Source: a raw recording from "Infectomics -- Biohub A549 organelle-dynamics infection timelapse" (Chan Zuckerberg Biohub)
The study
Live A549 human lung adenocarcinoma cells carrying fluorescent reporters are filmed over time on Mantis, a combined label-free and light-sheet microscope. With this marker the collection has 6 uninfected fields (well A2) and 30 Zika virus fields (MOI 5, five other wells), to follow organelles during infection.

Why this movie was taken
It is one of the uninfected control fields, well A2, with no virus or vehicle added. Left panel: fluorescence, green = TOMM20 (mitochondria), magenta = pAL17 (viral infection reporter). From general knowledge, not the record, such flavivirus sensors are anchored in the endoplasmic reticulum and move to the nucleus once cut by viral protease. Right panel: label-free phase of the same field, one plane. 61 frames, 30 min apart, from 5 h to 35 h after the other wells were infected; 0.227 µm per pixel. Fluorescence is a projection that may not span the cells' whole depth, shown at fixed contrast with gamma 0.7; the brightest parts can saturate. Bleaching, drift and focus are not corrected. Fields of this well may overlap. The field was not chosen for what it shows and may be uneventful.

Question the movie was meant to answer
Without virus, how do the cells, their mitochondria and the reporter's brightness and location behave over these 30 h, as a baseline for the infected wells?

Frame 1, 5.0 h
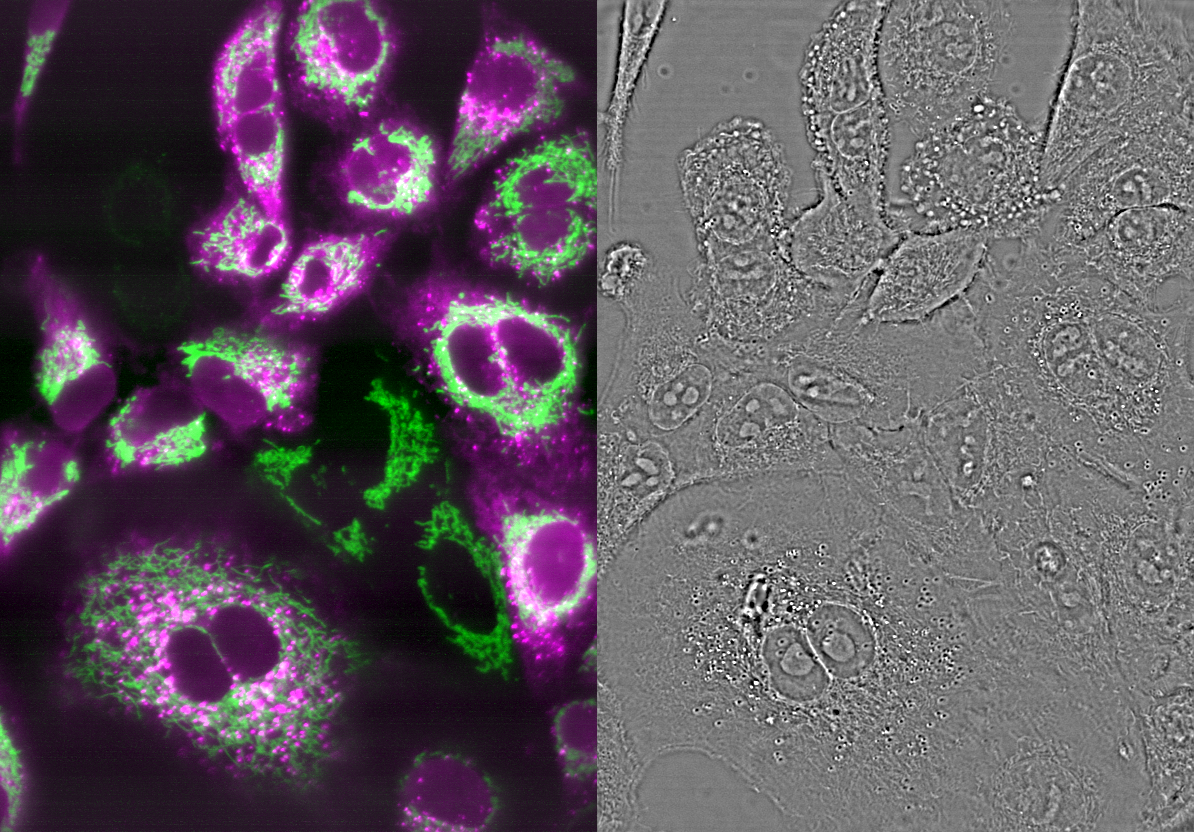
These A549 cells are an uninfected, spread epithelial-like population, and the film asks how their mitochondria and infection sensor behave when no virus is present. TOMM20, a receptor of the outer-membrane import machinery, outlines mitochondria, which fuse, divide and travel along microtubules. pAL17 is probably ER-anchored, as a published flavivirus sensor is (PMC9640912), and would release a nucleus-bound fragment when cut by viral protease; here no protease should exist, so any nuclear signal is background.

At this point the cells look viable and adherent, with intact nuclei, clear nucleoli and broad thin lamellae in phase. Most keep tubular mitochondria crowded around or to one side of the nucleus, while the giant binucleate cell spreads a finer network far into its cytoplasm. Paired nuclei appear elsewhere too. Some may mark failed cytokinesis or fusion, but others could simply be two cells packed side by side, since each nucleus often has its own mitochondrial mass and a thin pAL17 seam can lie between them.

Reporter expression varies widely: some cells show TOMM20 with almost no pAL17, and one phase-visible pair shows little of either. pAL17 gathers in perinuclear patches and puncta, yet several nuclei already carry a smooth, moderate signal. That could be uncut reporter above or below the nucleus in the projection, or leaky nuclear protein, so nuclear signal alone cannot mean infection.

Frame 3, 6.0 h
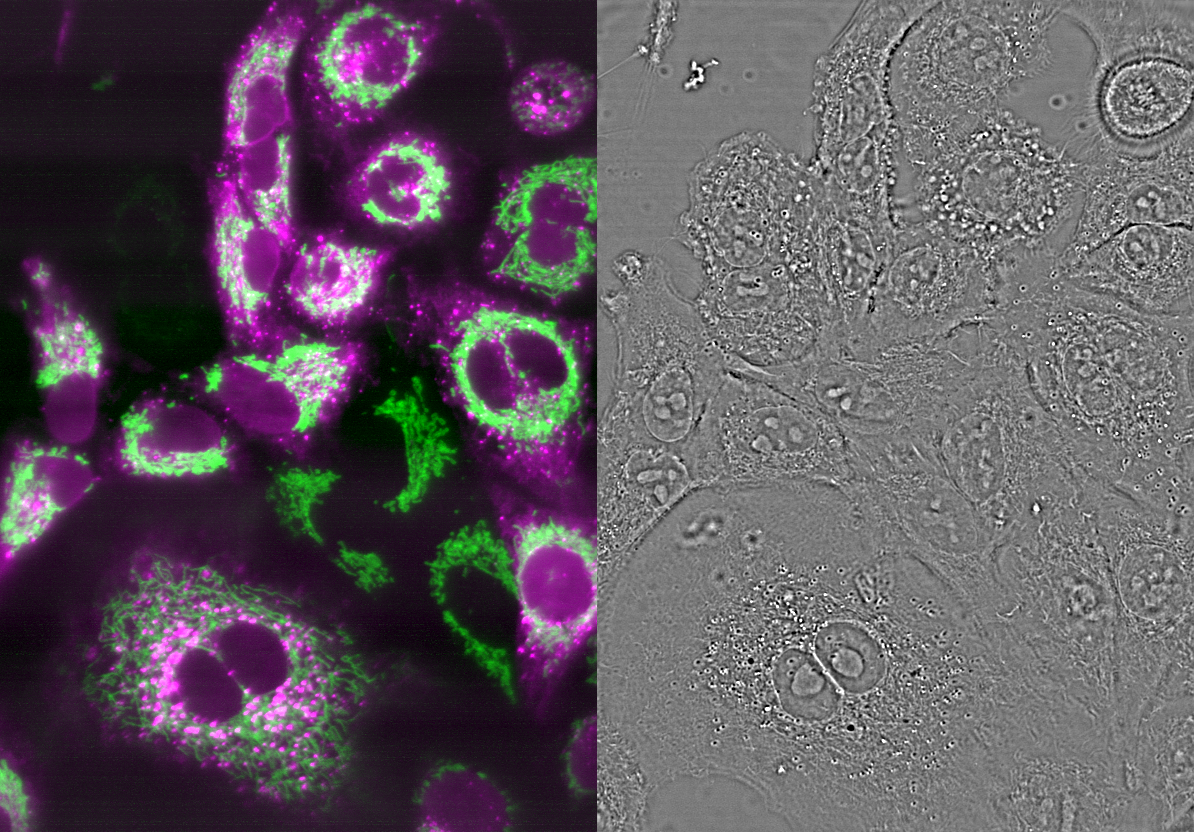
One cell near the top of the field rounds up, probably entering mitosis without any virus. It was broad at 5.0 h, had drawn in by 5.5 h while its nucleus was still distinct, and is now a refractile ball in phase. Its mitochondrial network and smooth nuclear pAL17 have given way to scattered signal and puncta, as expected if the nuclear envelope has broken down. Early death could also round it, but I see no blebbing; division or re-spreading would settle it.

The two small cells beside the elongated strip with two touching nuclei are flattening. Their thick edges fade in phase and nucleoli become visible; one stretches along the strip while its nucleus swells and gains pAL17. They are probably recent daughters re-entering interphase, though no division was filmed. Cell-cycle state and spreading may therefore change nuclear pAL17 without protease.

Elsewhere, mitochondria remain tubular and rearrange around nuclei, and the giant cell's network and reporter puncta persist.

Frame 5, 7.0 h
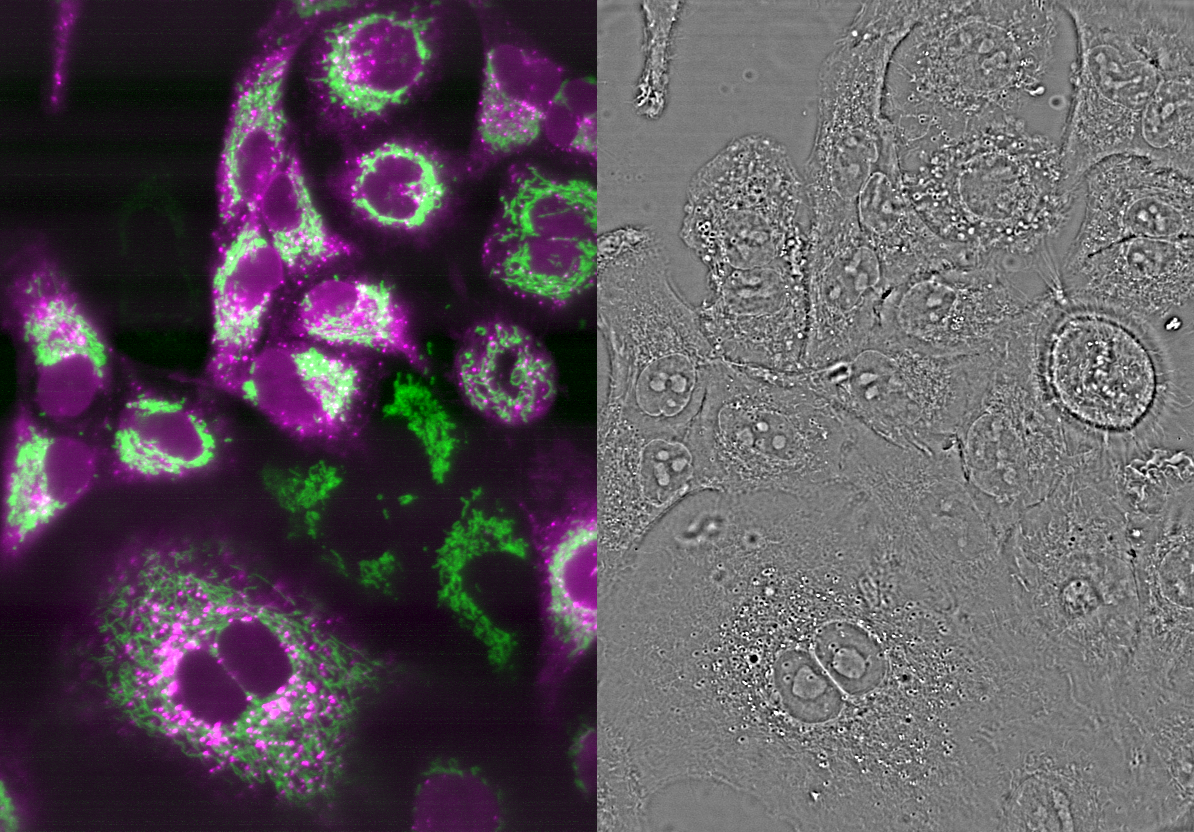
The rounded cell did divide, which settles the earlier doubt about death. By 6.5 h it had become two adjacent daughters, one edged with refractile blebs. These are probably late-cytokinesis blebs, as cortical tension is released, since they are gone by 7.0 h and both daughters lie flat with visible nucleoli. Their nuclei already carry smooth pAL17, with mitochondria gathered alongside. Such rapid return favours a soluble reporter pool that is re-imported once the envelope reforms, without any viral protease, though ER overlying the nucleus could still contribute.

The neighbouring cell with two nuclear compartments now appears to enter mitosis. It pulled in its margins by 6.5 h as its nuclear outlines blurred, and is now a ball held by thin retraction fibres. Its dense perinuclear mitochondria have dispersed into short tubules and loops around a TOMM20-poor centre, probably chromosomes and spindle. If it was truly binucleate, its chromosomes may share one division.

The two presumed earlier daughters continue spreading, with smooth nuclear pAL17.

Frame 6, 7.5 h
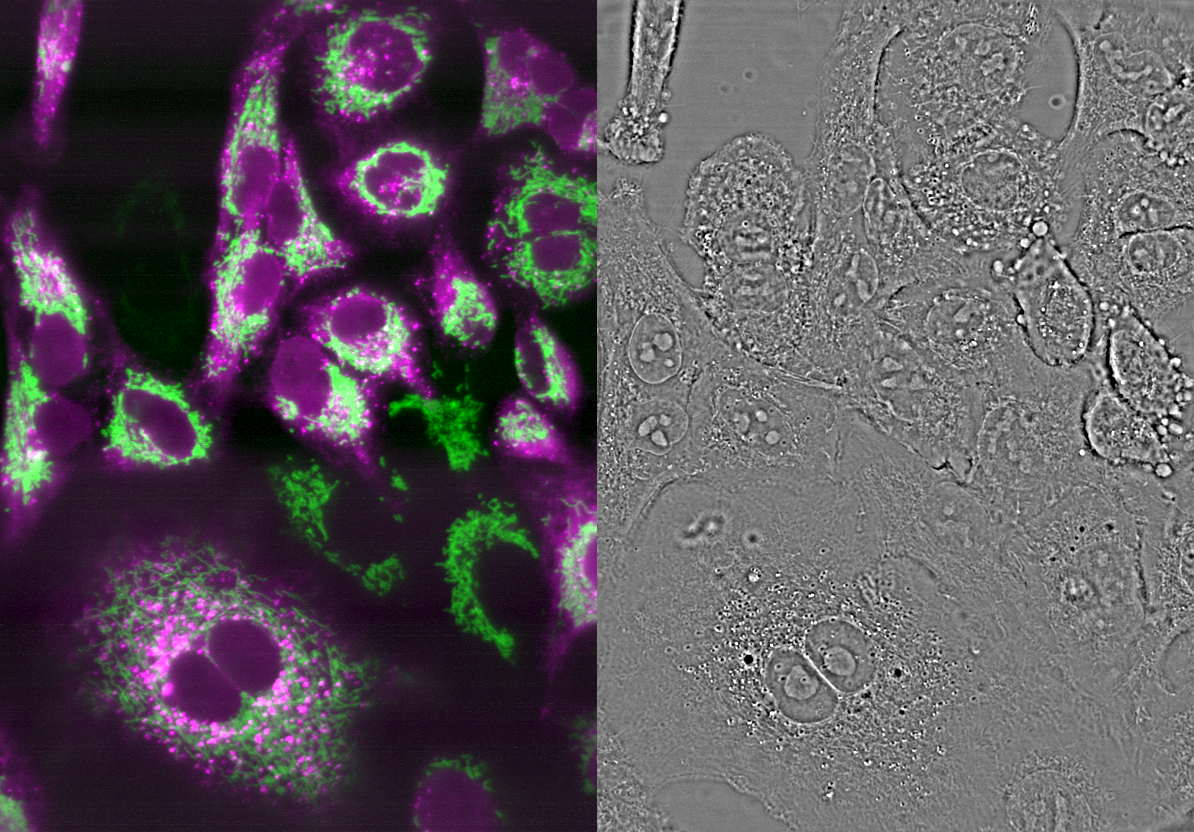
The rounded cell with two nuclear compartments has divided, apparently into three rather than two. In place of the single ball, three compact bodies now lie apart, one toward the old retraction fibres and two pressed together, each with its own mitochondria and thick, blebbed edges in phase. This fits a tripolar spindle: a binucleate cell usually carries extra centrosomes, and both chromosome sets would then be pulled toward three poles in one mitosis. Such daughters are often aneuploid. Nuclear outlines are visible in two bodies; the smallest has no clear nucleus, so it could lack chromosomes, and the touching pair could still re-fuse.

The dispersed mitochondria have been shared among all three and already cluster compactly or along the nucleus. pAL17 is mostly cytoplasmic and punctate in the upper daughter, so nuclear return is not yet obvious.

Elsewhere, an elongated cell pushes its blebbed, mitochondria-containing end into the open space at the top, while the giant cell's network and reporter puncta persist.

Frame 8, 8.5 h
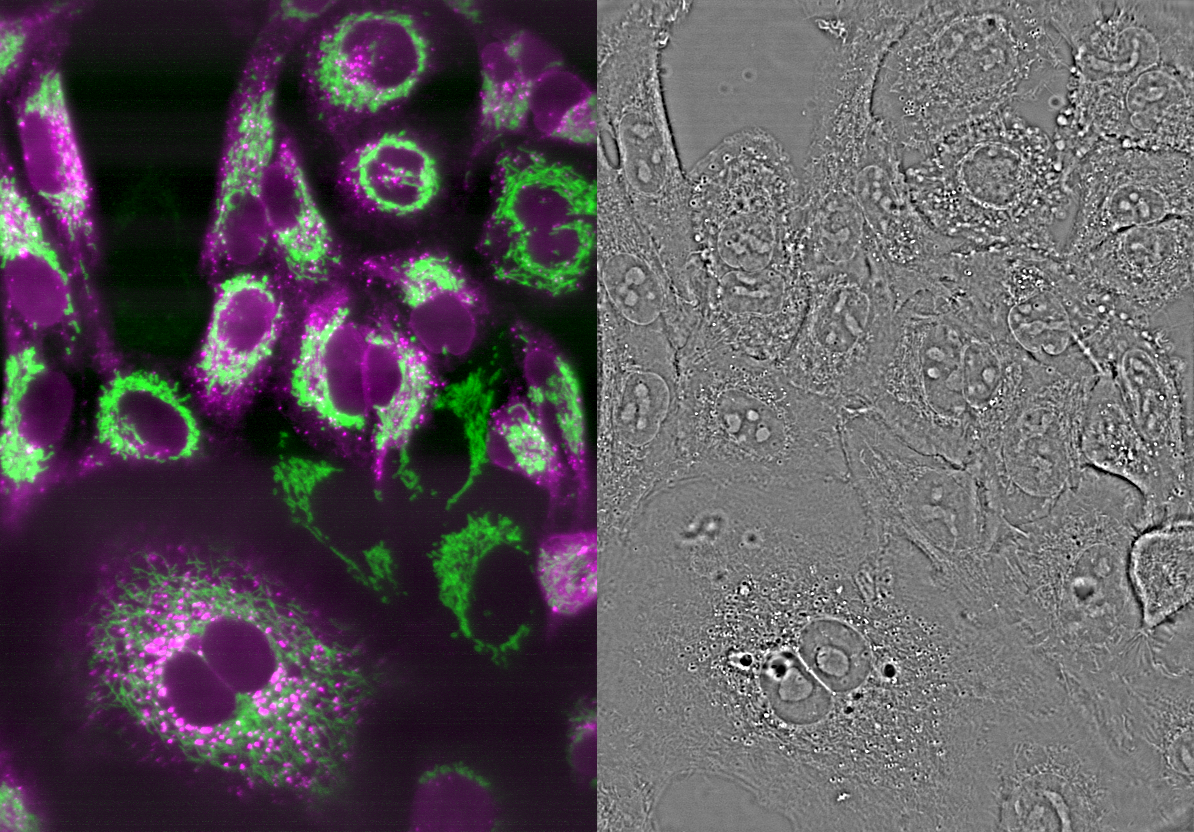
The three products of the presumed tripolar division are flattening at different speeds. The upper one is ahead: it has lost its blebs, shows nucleoli, and its smooth nucleus now carries pAL17, distinct by 8.0 h. This supports nuclear return of soluble reporter after mitosis without protease. A thin beaded strand still runs toward the other two, perhaps an unsevered midbody bridge. The compact one stays thick-edged, so whether it holds a nucleus remains open.

Two interphase neighbours have pressed together until their nuclei nearly touch, with a pAL17-rich seam between and mitochondria displaced to the outer sides. Separate mitochondrial masses favour tight packing or overlap over fusion, a caution against counting every paired nucleus as one binucleate cell.

The elongated cell at the top has crawled in along its neighbour, trading its blebbed end for a flat, extended process. At the right edge, another cell has abruptly contracted since 8.0 h into a thick, angular body, possibly entering mitosis.

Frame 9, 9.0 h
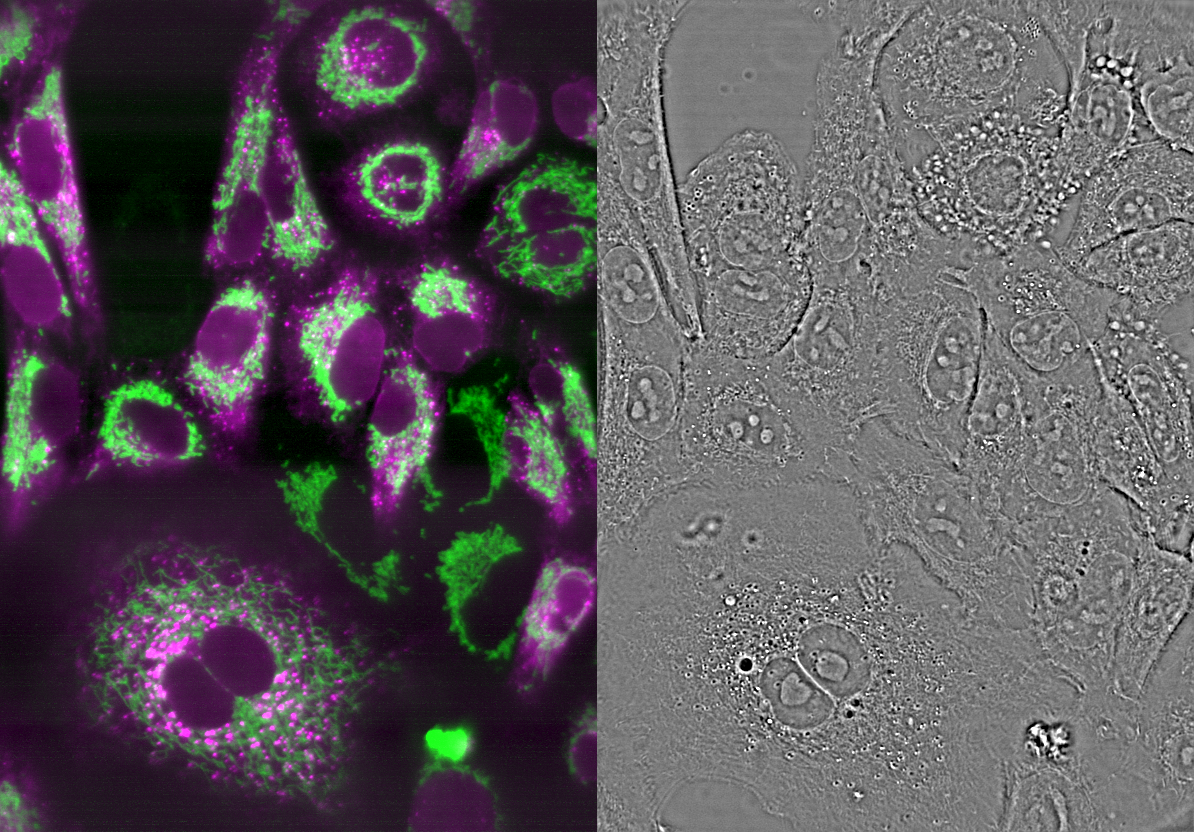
The contracted cell at the right edge leaves mitosis. Its large smooth pAL17 nucleus gave way to speckled signal when it thickened at 8.5 h, and at 9.0 h it is flattening into a smaller, elongated cell with mitochondria around one small, reformed nucleus that again holds pAL17. Its sister lies outside this field: an overlapping field of the same well shows a metaphase plate at 8.5 h and a second daughter at 9.0 h. Envelope breakdown and rebuilding thus removed and restored nuclear reporter within about an hour, without protease.

The two tightly pressed interphase neighbours have pulled apart, each taking its own nucleus and mitochondria. The pAL17 seam has opened into a gap with a distinct phase boundary, which strengthens the view that they were separate cells in contact, probably moved by ordinary crawling. The compact product of the presumed tripolar division is also losing its thick edges and elongating; a small pAL17-bearing area beside its mitochondria may be its nucleus.

An intense TOMM20-channel clump, granular and refractile in phase, has landed near the giant cell. It is probably debris from a dead cell elsewhere, possibly autofluorescent, since the cell beside it keeps its nucleus and no local death was seen.

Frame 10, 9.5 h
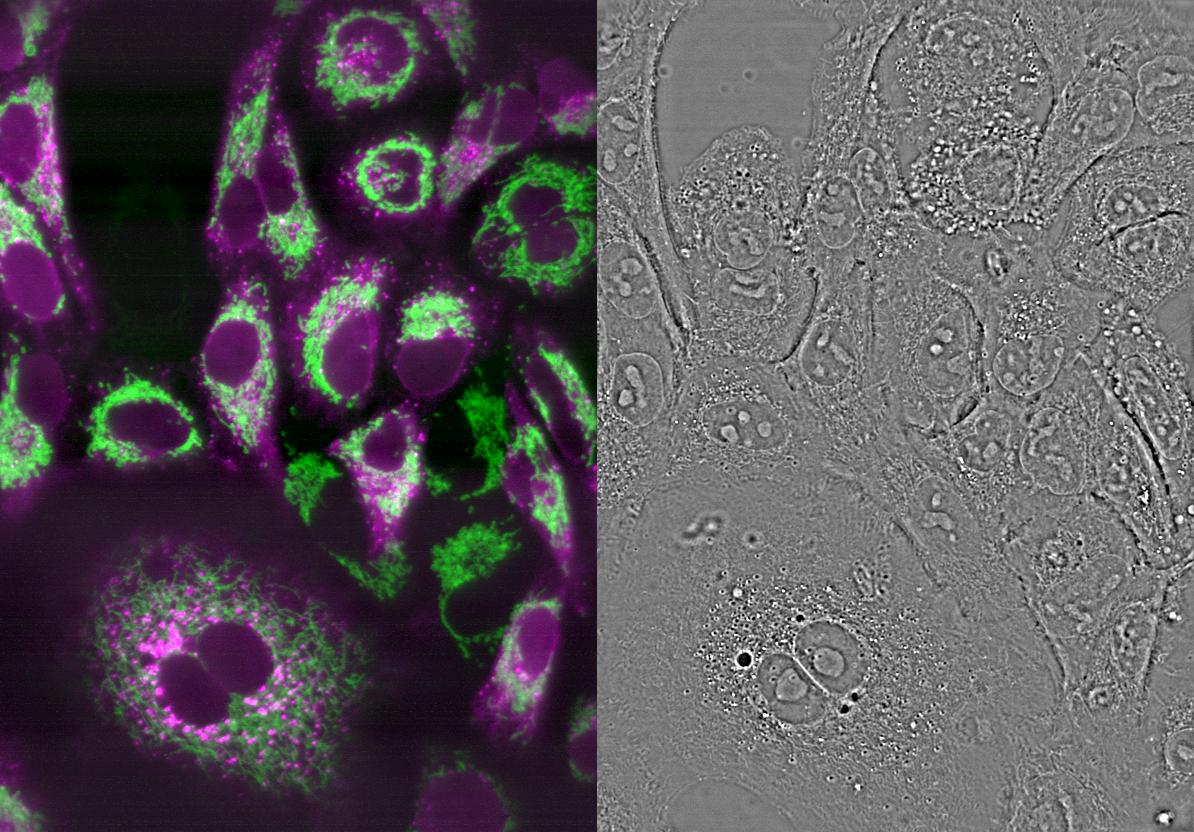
Mitochondria in the cells with little pAL17 are being rearranged around the nucleus without obvious fragmentation. In the cell nearest the giant one, a thin mitochondrial strand linked masses at two sides of the nucleus at 9.0 h. Now a gap separates them, and the lower mass lies as a broader patch with a tapered tail. The strand may have divided, or motors may have pulled its tubules toward either mass, though some could lie outside the imaged depth. Its neighbour keeps a similar long, curved strand, so such bridges seem ordinary here.

The dense TOMM20-channel clump has left its place near the giant cell while the cell beside it keeps a smooth pAL17 nucleus, supporting loose debris rather than local death.

Two reporter-positive cells bordering these change outline, one becoming triangular with a new lateral point, probably by crawling. Several nuclei combine a smooth pAL17 interior with a faint rim, consistent with both soluble and nuclear-envelope pools, without virus.

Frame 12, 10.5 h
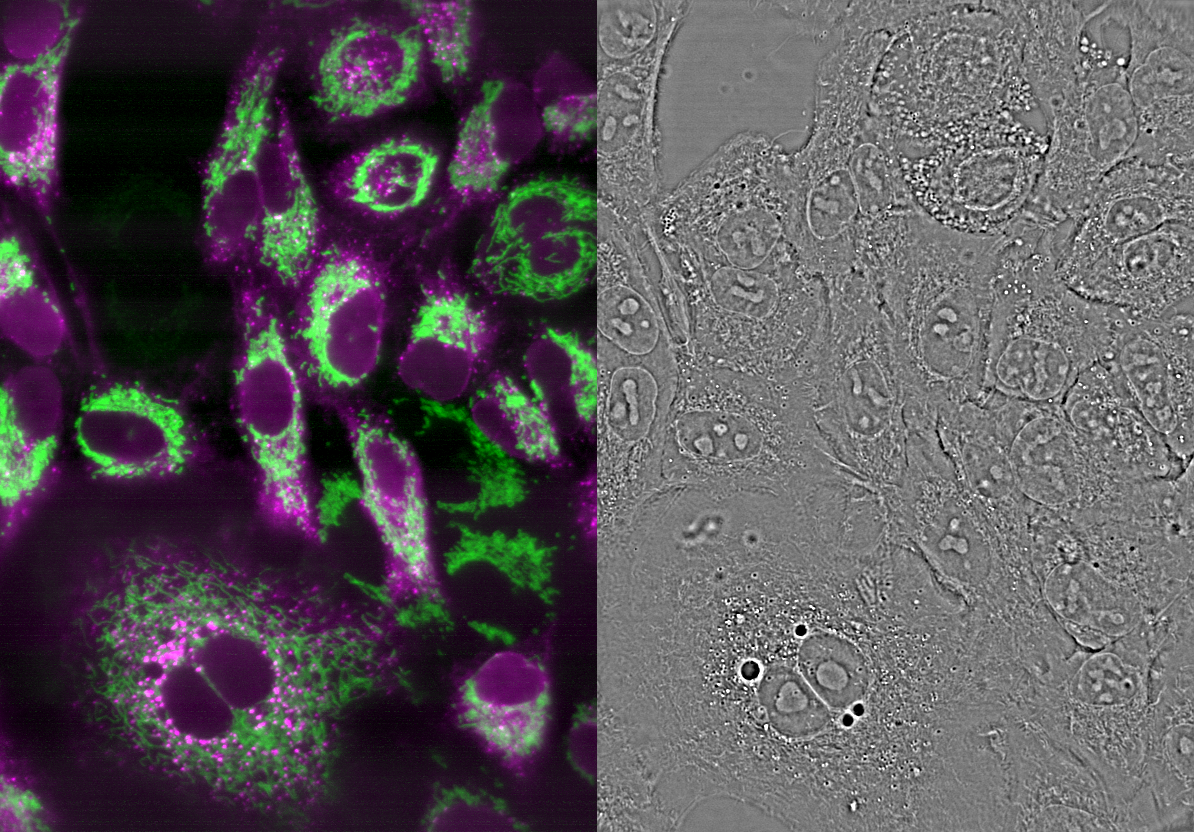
The giant binucleate cell extends its mitochondrial network into a lobe toward its low-pAL17 neighbour, which probably reflects outward transport along microtubules. Phase-dark globules beside its nuclei are growing: the largest has gone from about 2.9 to 3.6 µm across since 9.5 h and now sits in a gap lacking both TOMM20 and pAL17. They are dark where the dense nucleoli are bright, so fluid-filled vacuoles fit better than lipid droplets, which should be dense; focus could still alter their contrast and apparent size.

The low-pAL17 cell nearest it revises my earlier reading. The strand between its two mitochondrial masses was back at 10.0 h and gone again by 10.5 h, so the gap at 9.5 h was not a lasting separation; the tubule may break and reconnect, or leave the imaged depth. Its neighbour's long curved strand was reduced to an isolated piece by 10.0 h, while the main mass spread into a crescent around the nucleus.

The triangular reporter-positive cell has stretched into a spindle, and a lower neighbour has shortened with its mitochondria now below a rounder nucleus. Both keep nuclear pAL17, suggesting shape change rather than protease activity.

